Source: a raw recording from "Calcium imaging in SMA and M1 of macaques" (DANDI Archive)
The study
The authors expressed the calcium indicator GCaMP6f by AAV, preferentially in projection neurons, in deep layers of the supplementary motor area (SMA) or primary motor cortex (M1) of four rhesus macaques. They imaged through an implanted gradient-index lens with a head-mounted one-photon miniscope, at rest or during arm reaching, to compare activity between conditions and test for synchrony and repeating sequences.

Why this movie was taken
It is one of many recordings in that collection. Awake male macaque V, 4 years old, M1, at rest with no task or stimulus. GCaMP6f brightens as calcium rises with firing. Left: raw fluorescence, mostly out-of-focus glow. Right: same field as dF/F, local rise above each pixel's 25th percentile in this clip, diffuse background removed, 0 (black) to +1.8% (white), asinh scale; active neurons would be bright spots, fine speckle is noise, and tissue movement can outline blood vessels or steady spots. 150 frames, 0.2 s apart, 0 to 29.8 s; each averages two raw frames (10 Hz), pixels binned 4x4. The excerpt was placed around one randomly chosen event in the authors' table. One dropped frame was replaced by a neighbour. No motion or bleaching correction was made for this clip. Scale not recorded; the picture may be rotated or mirrored.

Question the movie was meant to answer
Which neurons in this M1 field, if any, show calcium changes at rest, when and where, and do any change together?

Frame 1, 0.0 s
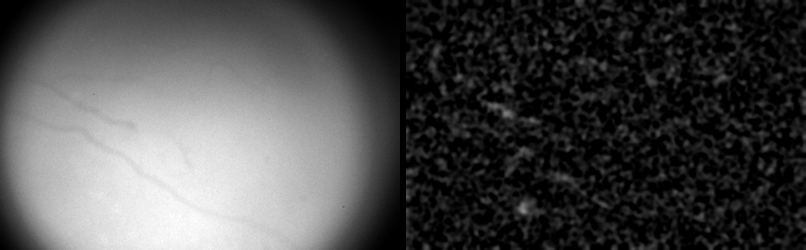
The tissue is primary motor cortex of an awake, resting macaque, where deep-layer projection neurons carry cortical output toward subcortical and spinal targets. In neurons expressing GCaMP6f, spikes open voltage-gated calcium channels. Calcium then binds the indicator, which brightens within tens to hundreds of milliseconds and fades over roughly a second as pumps and buffers clear it, so each transient is a smoothed report of firing. Even without movement, M1 neurons usually keep firing at low rates, driven by thalamic and cortical input. The experiment asks which cells do so here, and whether any rise together.

At the start, most of the field shows no resolvable transient. Labelled cells and neuropil out of focus probably supply most of the diffuse raw glow, and blood vessels cross it as dark lines because haemoglobin absorbs light. One compact spot, below the longer vessel and clear of both main vessels, stands above its own baseline and is the best candidate for an active neuron, perhaps already mid-transient. The elongated streaks follow the vessels, so slight tissue displacement or changing vessel calibre explains them better than firing. A single frame cannot show whether the spot is rising, decaying or merely shifted; a neuron should fade with calcium clearance, independently of the vessel streaks.

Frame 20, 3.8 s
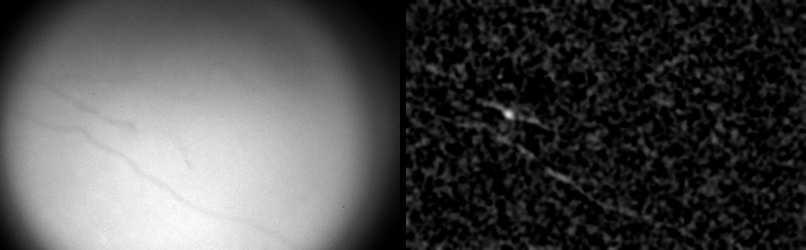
Individual M1 neurons appear to fire at different times rather than together. The candidate below the longer vessel loses more than half its signal within 0.2 s, recovers a little near 1 s, then fades in place to a faint trace by 3.8 s. This supports reading it as a neuron, probably still firing a few spikes while calcium is cleared. As it fades, a second cell near the field's edge, just above the start of the shorter vessel, brightens within 0.6 s, stays bright to about 1.4 s, and still keeps about a third of its peak from 2.6 to 3.8 s. The fast rise in a compact, fixed place suggests a spike burst; the long tail is slower than GCaMP6f clearance alone, so firing probably continued at a lower rate.

A third spot, on the shorter vessel, is already raised at the start and roughly doubles by 3.4 to 3.8 s. It stays raised at 2.0 and 3.2 s, when the vessel streaks are weak, and also when the tissue shift is allowed for, so a neuron there is probably firing. Displacement adds flicker but does not account for the climb. These staggered changes give no evidence of synchrony.

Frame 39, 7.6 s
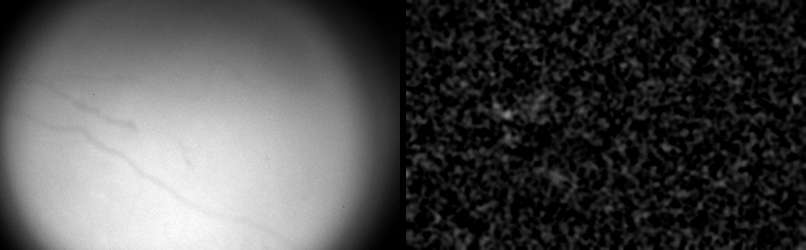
A neuron on the shorter vessel probably keeps firing through this interval. Its spot weakens between 3.8 and 5.6 s, partly recovers from 6.4 to 6.8 s, then fades, yet it stays raised throughout. One GCaMP6f transient should not last this long, so the cell would have to keep firing in small bursts. The spot is sometimes stretched along the vessel, and tissue displacement adds flicker from sample to sample, but the raised level remains when the shift is allowed for, so calcium explains most of it.

A new compact source lights up below the longer vessel at 6.6 and 6.8 s and is gone by 7.0 s. It sits apart from the vessels, so a neuron there may have fired a brief burst, although the loss is fast. The cell near the field's edge only finishes its slow fade, and the first candidate below the longer vessel stays quiet.

A patch on the longer vessel appears at 4.4, 5.6 and 7.0 s but not clearly in between. It lies along the vessel and flickers with tissue movement, so I would not count it as a neuron firing with the others.

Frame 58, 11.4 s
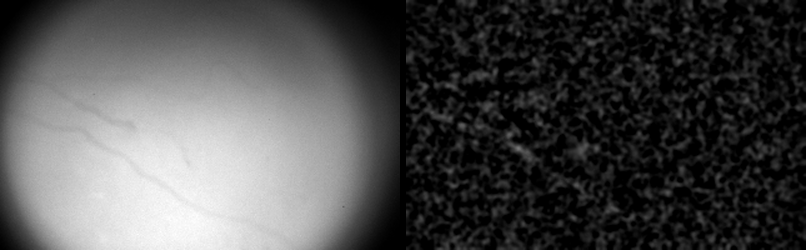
A neuron below the longer vessel probably fires a strong spike burst just after 7.6 s. By 8.2 s its calcium signal is bright enough to stand out in raw fluorescence, while the vessel streaks are almost absent, so tissue movement is a poor explanation. The signal falls sharply by 8.8 s and is only a trace at 9.6 s, as expected when firing stops and pumps and buffers clear calcium.

At 8.8 s a second compact source just above it has become the brighter of the two. Because both sources are visible together, displacement of one cell cannot easily explain them. The same place flashed at 6.6 to 6.8 s while the lower cell was silent, so this is more likely a neighbouring neuron firing slightly later, perhaps through shared input, than a process of the same cell. Their signals overlap but do not peak together, so this is local, staggered activity, not field-wide synchrony.

The spot on the shorter vessel meanwhile loses most of its remaining signal, as if its long firing has ended. From 10.2 to 11.4 s the two lower sources are quiet. Signal instead returns along the longer vessel, more likely from tissue movement than firing.

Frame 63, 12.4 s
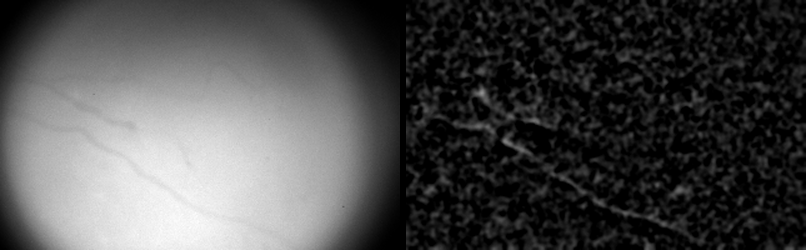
A neuron beside the shorter vessel probably fires a brief burst. It lies just off the vessel, clearly nearer the field's edge than the spot that stayed raised earlier, which is now silent, so this is a different cell. Its signal begins at 11.6 s, emerges by 11.8 s and peaks at 12.2 s as a compact source, when the vessel streaks are weaker than at 12.0 or 12.4 s. That mismatch favours calcium entry over displacement. By 12.4 s the source is dimmer and drawn out as the streaks return, so movement probably distorts its shape.

The streaks strengthen at 11.6, 12.0 and 12.4 s and weaken between, along both vessels and at the shorter vessel's blunt end. Awake macaque hearts beat about two to three times a second [PMC11180203], so a roughly 0.4 s rhythm would suit pulsation, although this sampling could alias a different rate.

A faint spot beyond the longer vessel, at 11.8 and 12.4 s only, is too intermittent to call firing. No two neurons convincingly rise together.

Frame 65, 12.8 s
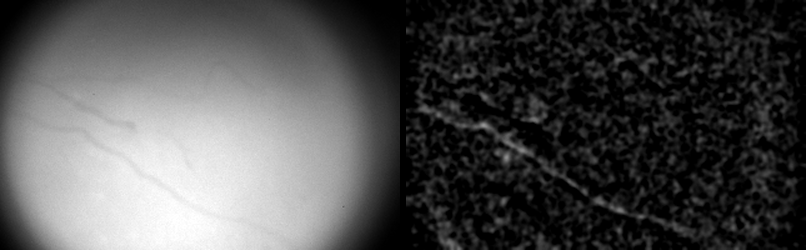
The neuron beside the shorter vessel probably stops bursting and clears its calcium. Its source is smaller and fainter at 12.6 s, when the vessel streaks are weak. At 12.8 s it looks like only a thin streak along the vessel edge, but somewhat under half of the 12.2 s peak remains once tissue shift is allowed for. A fall to about half within 0.6 s suits GCaMP6f after a brief burst.

Tissue movement dominates the rest of the picture. The streaks return at 12.8 s, continuing the roughly 0.4 s alternation, and now faintly trace a fine vessel on the far side of the field too, so the whole tissue probably shifts, perhaps with the pulse. A patch beside the shorter vessel's blunt end brightens with them and cannot be called firing. A small spot just below the longer vessel rises at 12.6 and 12.8 s by more than the shift explains, so a neuron may be starting to fire there.

Well below the longer vessel, near the field's edge, a compact spot appears at 12.6 s, when streaks are weak, and falls to well under half by 12.8 s. A very brief neuronal transient is possible, but it is too short to accept firmly. No synchrony is evident.

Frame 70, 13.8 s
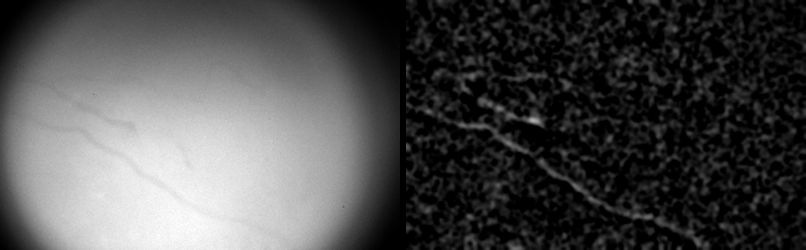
A neuron just below the longer vessel probably fires a weak burst. Its spot, which I had left open at 12.8 s, stays bright at 13.0 s as the vessel streaks weaken, then falls to about half by 13.2 s although they return, and is nearly gone by 13.6 s. That course favours calcium over movement. Farther below, a diffuse source is faint at 13.2 s, clearest at 13.4 s, and fades by 13.8 s. It may be a dimmer or out-of-focus neuron firing slightly later, so the pair is staggered rather than synchronous.

The source at the shorter vessel's blunt end strengthens from 13.0 to 13.4 s and stays bright, but stretches along the vessel by 13.8 s. It largely vanishes when tissue displacement is allowed for, so displacement explains it. The longer vessel's streaks now persist from 13.2 to 13.8 s because a slow shift is added to the quicker rhythm. The break in the 0.4 s alternation is also what a beat slightly slower than that would give at this sampling, so it does not rule out the pulse.

A spot near the lower edge brightens at 13.6 s and falls to roughly half by 13.8 s, perhaps another brief burst. A single-sample patch beyond the shorter vessel at 13.4 s is too brief to call firing.

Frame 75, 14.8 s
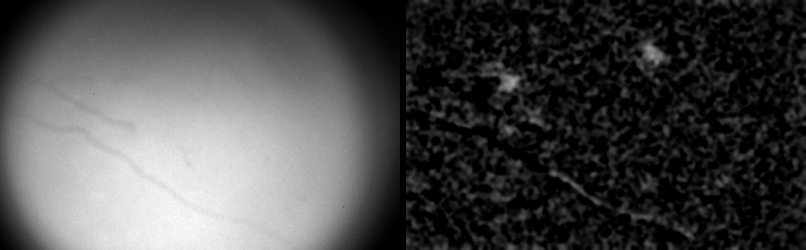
A neuron on the far side of the field, near the fine vessel, probably fires a spike burst. Its calcium signal is faint at 14.4 s, clearer at 14.6 s and bright by 14.8 s, climbing steadily while the vessel streaks strengthen and then weaken. Movement alone would be expected to follow the streaks, so calcium entry explains the rise better. Its broad outline suggests a cell out of focus.

A second source, just above the shorter vessel, probably marks another neuron firing twice. It jumps at 14.0 s, declines to about half by 14.6 s, and jumps again at 14.8 s. These steps remain when tissue displacement is allowed for, and the fall between them suits calcium clearance. The two cells are both bright at 14.8 s, but the far-side one began about 0.4 s earlier, so there is no shared onset.

The blunt-end source brightens with the streaks at 13.8, 14.2 and 14.6 s, supporting movement. This renewed 0.4 s alternation fits pulsation.

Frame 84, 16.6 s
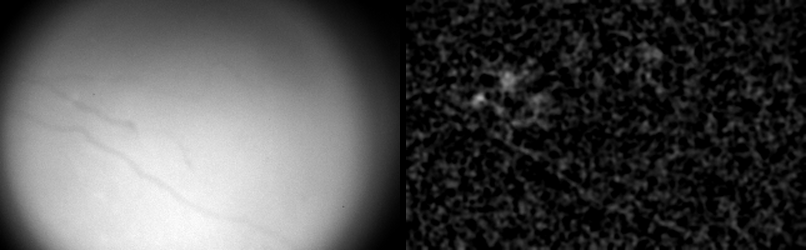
The far-side neuron near the fine vessel probably ends its main burst but clears calcium slowly. Its signal dims from 14.8 to 15.2 s, recovers slightly at 15.6 s, and still holds about half its peak at 16.6 s. That is slow for a single brief burst, so later spikes probably prolonged it.

The source above the shorter vessel falls by 15.4 s, rises a little at 15.6 s, and brightens again at 16.6 s. In that same sample a compact spot on the vessel lights up, almost touching the place active at 12.2 s but on the vessel itself, together with a dimmer, diffuse patch above the blunt end. The vessel streaks are weak then, and the three rises remain when tissue shift is allowed for, although the one above the vessel is only slightly larger than noise. Neurons may therefore be starting to fire together here, the best hint of local co-activity so far. Overlapping rises of this size could still arise by chance.

The blunt-end signal from 15.2 to 16.0 s curves along the vessel, which again suggests displacement.

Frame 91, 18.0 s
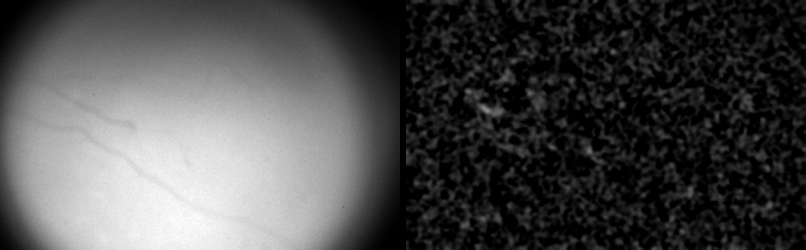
The sources that rose at 16.6 s now clear calcium. The neuron above the shorter vessel stays raised through 17.0 s, dims at 17.2 s and continues downward to 18.0 s, while streaks along the longer vessel come and go, which strengthens its case as a neuron.

The spot on the shorter vessel and the diffuse patch above the blunt end also decline in place once tissue shift is allowed for, the patch falling by half within about 0.6 s. Movement adds the flicker on the vessel, where the spot seems to dim, return and disappear, but transient-like decays at all three places keep the shared onset at 16.6 s plausible. At 17.6 to 17.8 s the signal beside the vessel returns at the place active at 12.2 s, perhaps a weak burst there. By 18.0 s it is a streak along the vessel, so displacement shapes it.

A compact source flashes at 17.8 s near the lower end of the thin vessel above the longer one. A neuron may have fired there, but its collapse within 0.2 s is fast for GCaMP6f clearance. The far-side neuron still holds about a third of its peak, fading slowly.

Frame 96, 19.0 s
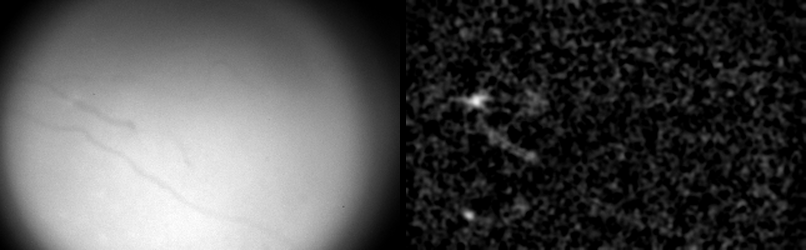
A neuron on the shorter vessel probably fires a strong spike burst just before 18.8 s. No source stands out there at 18.6 s, yet within 0.2 s its calcium signal is among the brightest so far, and it also shows in raw fluorescence as a pale spot breaking the dark vessel. It stays about as bright and in place at 19.0 s while the longer vessel's streak strengthens, so movement is a poor explanation. This is the place that rose at 16.6 s, on the vessel, not the adjoining one active at 12.2 s, which stays near baseline; two neighbouring cells therefore probably lie side by side here. The signal's sideways arms may be processes, though overlying blood could shape them.

The neuron below the longer vessel that was bright at the first moment of the movie rises again at 18.4 s, before the main burst, and stays raised at 19.0 s. Farther toward the field's edge a compact source is faint at 18.8 s and bright at 19.0 s, at the place that flashed at 13.6 s, so a neuron there probably fires again. The onsets fall within about half a second of one another, which is close but not simultaneous.

The patch above the blunt end was also present at 18.0 and 18.4 s, so it shares no onset. The patch on the longer vessel probably still reflects tissue shift.

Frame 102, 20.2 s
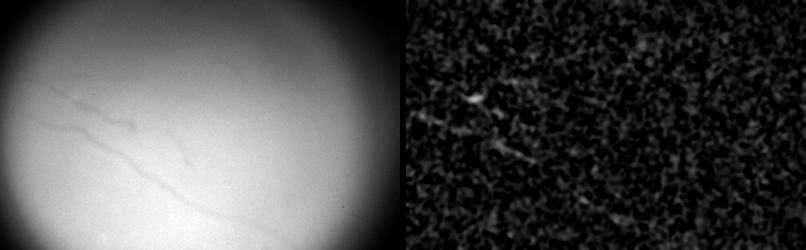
The neuron on the shorter vessel probably stops its burst and clears calcium. Its source shrinks and dims from 19.0 to 20.0 s, still in place, to about half its peak, while the vessel streaks switch on and off. That largely independent decay suits GCaMP6f with some continued firing and makes this one of the clearest neurons so far. At 20.2 s the source looks brighter but flattened along with the streaks. The change nearly disappears when tissue shift is allowed for, so displacement explains it better than a new burst.

The compact source near the field's edge, far below the longer vessel, falls to less than half by 19.2 s and to a faint trace by 19.4 s. That is quick, but similar to its fall after 13.6 s, as a brief burst in a small number of spikes would give. The dimmer, diffuse source below the longer vessel stays raised to 19.4 s, then fades by 19.8 s. It is probably the out-of-focus neuron that was bright at the start of the movie.

The streaks strengthen along the longer vessel at 19.4, 19.8 and 20.2 s, a rhythm compatible with pulsation but close to the sampling limit. The patch above the blunt end brightens for a single sample at 19.8 s with them, so it is no evidence of co-activity.

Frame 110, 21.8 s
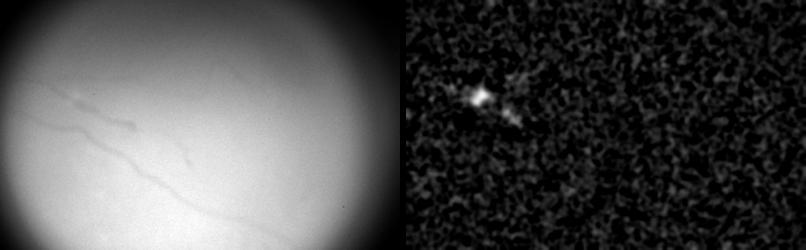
Two adjoining neurons at the shorter vessel probably fire in turn. The one on the vessel goes first: its calcium signal jumps at 20.4 s as the vessel streaks nearly vanish, peaks by 20.6 s, and then dims and shrinks through 21.4 s, as expected while calcium is cleared.

Before clearance finishes, the source becomes broader and brighter by 21.6 s and remains so at 21.8 s after the longer vessel's streaks fade. The new signal centres beside the vessel, at the place active at 12.2 s, rather than on it. The neighbouring neuron has therefore probably fired its own strong burst about 1.2 s after the first, while the cell on the vessel gains only a little. A shift of one cell is unlikely, because the part on the vessel stays bright. The two cells may share synaptic drive, though the input is unseen.

The neuron above the vessel brightens weakly at 21.4 s. At 21.8 s a dimmer patch appears toward the blunt end, over the spot that stayed raised early in the movie. That cell may have fired, but the patch lies along the vessel and appears in only one sample, so synchrony is not established.

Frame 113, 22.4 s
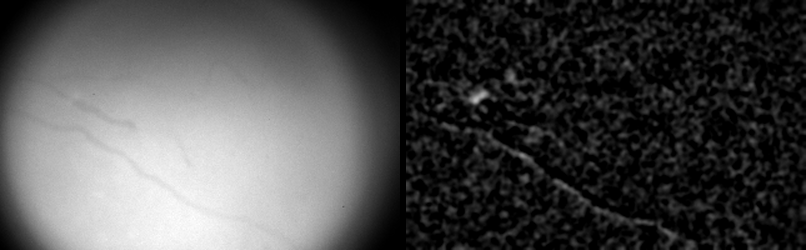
The neuron beside the shorter vessel probably ends its burst, and it and the one on the vessel both clear calcium. Their joint source stays bright at 22.0 s, then shrinks and dims through 22.2 and 22.4 s without moving away. The longer vessel's streaks meanwhile return, weaken and return more strongly, so the decline does not follow tissue movement. By 22.4 s the neighbour has lost about half its signal and the cell on the vessel about a third; further spikes may be slowing the decay, but the interval is too short to tell.

The patch toward the blunt end is gone by 22.0 s, too fast for ordinary GCaMP6f clearance. This weakens my suggestion that a cell there fired; displacement along the vessel fits better.

Above the shorter vessel, a small spot is faint at 22.2 s and clearer at 22.4 s, so the neuron active at 16.6 s probably still fires weakly. A dim, diffuse source near the thin vessel's lower end shows only at 22.0 and 22.2 s, so firing there is uncertain. Neither shares the burst's onset, giving no evidence of synchrony.

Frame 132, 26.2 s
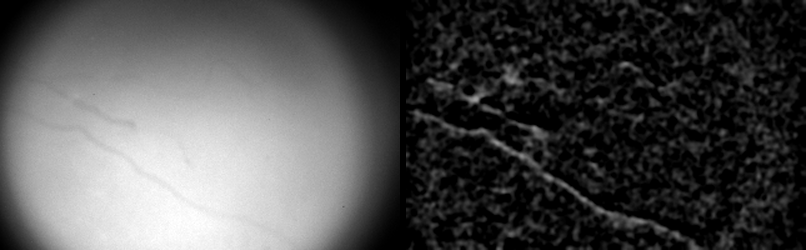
The neuron on the shorter vessel fires its third strong burst in about five seconds, probably because synaptic drive persists. Its leftover calcium signal is still weak at 23.0 s, then is among the brightest yet by 23.6 s, when the vessel streaks are almost absent. The adjoining cell beside the vessel barely changes in that sample. Clearance dims the source through 25.6 s, a slow decay that later spikes may have prolonged. By 26.2 s only a streaky remnant lies along the vessel.

The neuron above the shorter vessel is weakly raised at 24.0 to 24.6 s, steps up at 24.8 s and then stays raised; its broad, dim signal suggests an out-of-focus cell that keeps firing. A neuron below the longer vessel, the one active near 8.2 s, fires its own burst just before 25.0 s. It stands out in raw fluorescence, then falls to a trace by 26.2 s.

These two onsets lie within about 0.2 s, which could mean shared input or chance. The main neuron began over a second earlier, so the three did not start together. Streaks along all the vessels at 26.2 s indicate renewed tissue movement.

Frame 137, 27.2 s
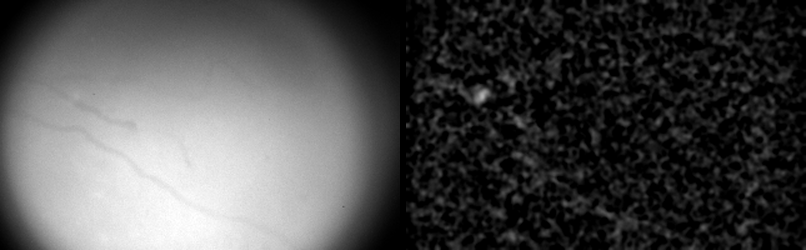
The neuron beside the shorter vessel, not the one on it, probably starts a burst as the neuron above goes quiet. On the vessel, only a small streaky remnant remains through 26.6 s. The signal is drawn out along the vessel at 26.8 s, then by 27.0 s a compact bright source appears just off the vessel, at the place active at 12.2 and 21.6 s, while the part on the vessel hardly changes. It persists at 27.2 s, when the vessel streaks have almost vanished, so calcium entry explains it better than displacement.

The neuron above the vessel is bright at 26.4 s while the longer vessel's streaks weaken, so it probably fired more spikes. It then shrinks and dims by 27.2 s, as expected while calcium is cleared. The two overlap but change in opposite directions, which argues against synchrony here. Far below the longer vessel, near the field's edge, the source active at 19.0 s flashes again at 26.6 s and halves by 26.8 s, another brief, separate burst.

The blunt-end signal mostly lies along the vessel and is lost with the streaks, so displacement still explains it best. The streaks are stronger at 26.2, 26.6 and 27.0 s, again compatible with pulsation.

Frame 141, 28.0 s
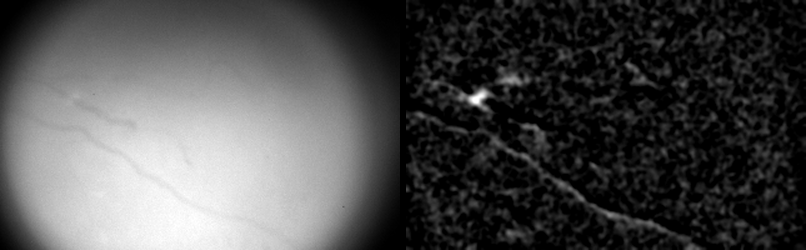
The neighbouring neurons by the shorter vessel fire again, but the first two probably about 0.4 s apart. The neuron above the vessel leads: its calcium signal is only a thin trace at 27.4 s, then becomes a broad, rounded source at 27.6 s. It is still there at 27.8 s, slightly smaller, and dims and flattens by 28.0 s. The rounded shape, off the vessel, favours calcium entry over displacement, and its breadth again suggests an out-of-focus cell.

The cell beside the vessel meanwhile clears calcium from its 27.0 s burst, and by 27.8 s mainly a vessel-shaped outline remains. By 28.0 s the cell on the vessel is among the brightest sources yet and shows in raw fluorescence as a pale spot, so a new strong burst is likely. The cell beside it also begins to rise in that sample, a possible shared onset between these two adjoining cells, although their signals are hard to separate. Streaks strengthen along all the vessels, including the far-side one, so tissue shift probably adds to the angular shape.

Recurrent firing in these cells could reflect shared drive, but the lead of the neuron above argues against synchrony with it. The blunt-end signal still follows the vessel, as displacement would.

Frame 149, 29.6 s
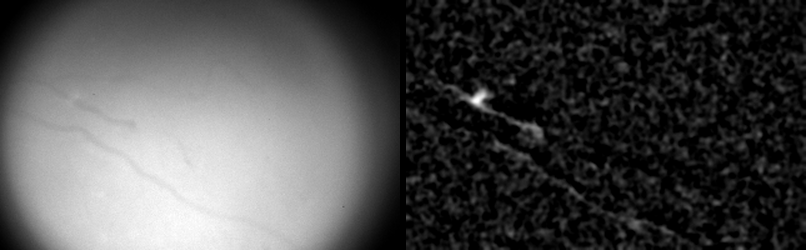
The neuron on the shorter vessel completes its strong burst and then clears calcium slowly. Its source is largest and brightest at 28.2 s, just as the vessel streaks weaken, which confirms that the rise at 28.0 s was mainly calcium entry. The adjoining cell beside the vessel peaks in the same sample, by more than spill-over from its neighbour seems to explain, so the two probably fired together within about 0.2 s. Both then dim gradually but stay clearly raised at 29.6 s, the cell on the vessel at about half its peak. A decay this long probably means that extra spikes kept topping up calcium, although tissue shift along the vessel, strong at 29.4 s, may add to the forked outline.

The neuron above the vessel fades to a faint patch by 28.2 s and is no longer distinct at 28.6 s, so it stops while the others peak.

The blunt-end signal curves around the vessel tip and is continuous with the vessel's streak at 29.4 and 29.6 s, so displacement still explains it best. No neuron elsewhere convincingly fires, leaving activity here local and recurrent.

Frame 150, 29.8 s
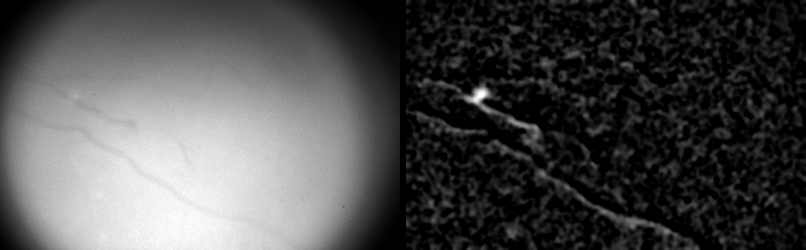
The neuron beside the shorter vessel probably fires again while the one on the vessel still holds raised calcium. The source becomes rounder and brighter within 0.2 s, and the gain centres just off the vessel's upper edge, at the neighbour's place, while the part on the vessel stays level. Streaks strengthen in the same sample along both main vessels and appear along fine vessels that were not outlined at 29.6 s, so the tissue also shifts. A shift just as large at 29.4 s did not brighten this place, however, so calcium entry explains the gain better. The clip ends before a decay could test that.

The blunt-end signal sharpens into a curved line continuous with the vessel, as displacement would. No other neuron convincingly joins in.

Over the clip, this resting M1 field shows a few intermittently active cells, with two adjoining neurons at the shorter vessel bursting repeatedly in the last third. Most onsets are staggered. The rise at several places near 16.6 s and that of the two adjoining cells near 28 s are the only hints of a shared start.

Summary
In resting M1, spikes in deep-layer projection neurons admit calcium, GCaMP6f brightens, and the signal fades over roughly a second as calcium is cleared, or more slowly if firing continues. Most of the field stayed quiet while a few cells fired intermittently. A cell below the longer vessel was active at 0.0 s and again from 18.4 to 19.4 s, another near the field's edge peaked at 0.6 s, and a spot on the shorter vessel stayed raised for about the first eight seconds. Two further cells below the longer vessel peaked in turn at 8.2 and 8.8 s; the second had flashed at 6.6–6.8 s. A far-side neuron rose by 14.8 s and faded over several seconds. Two adjoining neurons then dominated. The one on the shorter vessel fired weakly at 16.6 s and strongly at 18.8, 20.4, 23.6 and 28.0 s. The one just beside it fired at 12.2, 21.6, 27.0 and 28.2 s, and probably at 29.8 s. A dimmer, probably out-of-focus neuron above them was active at 14.0–17.0 s, 24.8–26.8 s and 27.6–28.0 s. Tissue movement repeatedly outlined the vessels, strongly at 12.8, 26.2 and 29.8 s.

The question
The movie answers this partly. It shows most clearly that a few neurons are active at rest: the one on the shorter vessel, its neighbour beside it, and one below the longer vessel (8.2 and 25.0 s). The early spot on the shorter vessel, the cell near the field's edge, the far-side neuron and the one above the shorter vessel are probable. Most onsets are staggered. The best hints of firing together are at 16.6 s, when the neuron on the vessel, a diffuse patch above the blunt end and, weakly, the neuron above it rose in the same sample, and at 28.0–28.2 s, when the two adjoining cells rose together. The first could be chance, because random shifts of the signals in time often gave as many overlaps. Synchrony is therefore neither shown nor ruled out. Sources at the blunt end itself are mostly displacement, since they nearly vanish when the tissue shift is removed.

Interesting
1. Two cells lying less than about one cell width apart at the shorter vessel fire at different times: the one beside the vessel alone at 12.2 s, the one on it alone at 18.8 s, then about 1.2 s apart near 21 s and together near 28 s. This could mean partly shared synaptic drive or, less likely, two compartments of one cell. I am fairly sure that there are two sources, less sure that they are two neurons. Two-photon imaging of the same place could settle it.

2. The neuron on the vessel shifts from occasional activity to strong bursts about two to four seconds apart. Changed synaptic drive, arousal or small unseen movements could cause this. I am fairly sure of the recurrence, not its cause. Longer recordings with muscle activity, pupil and video could test it.

3. The tissue moves mainly at about 2.2–2.3 cycles per second, near 135 per minute, and did so in another resting recording from this animal. Awake macaque hearts beat at about 120–180 per minute [PMC11180203], so arterial pulsation is the likely cause, on top of a slow drift. A faster true rate near 2.7 per second could be aliased to this value, but would still lie in the heart's range. Faster imaging with a heartbeat record, plus a calcium-insensitive fluorophore, could confirm it.

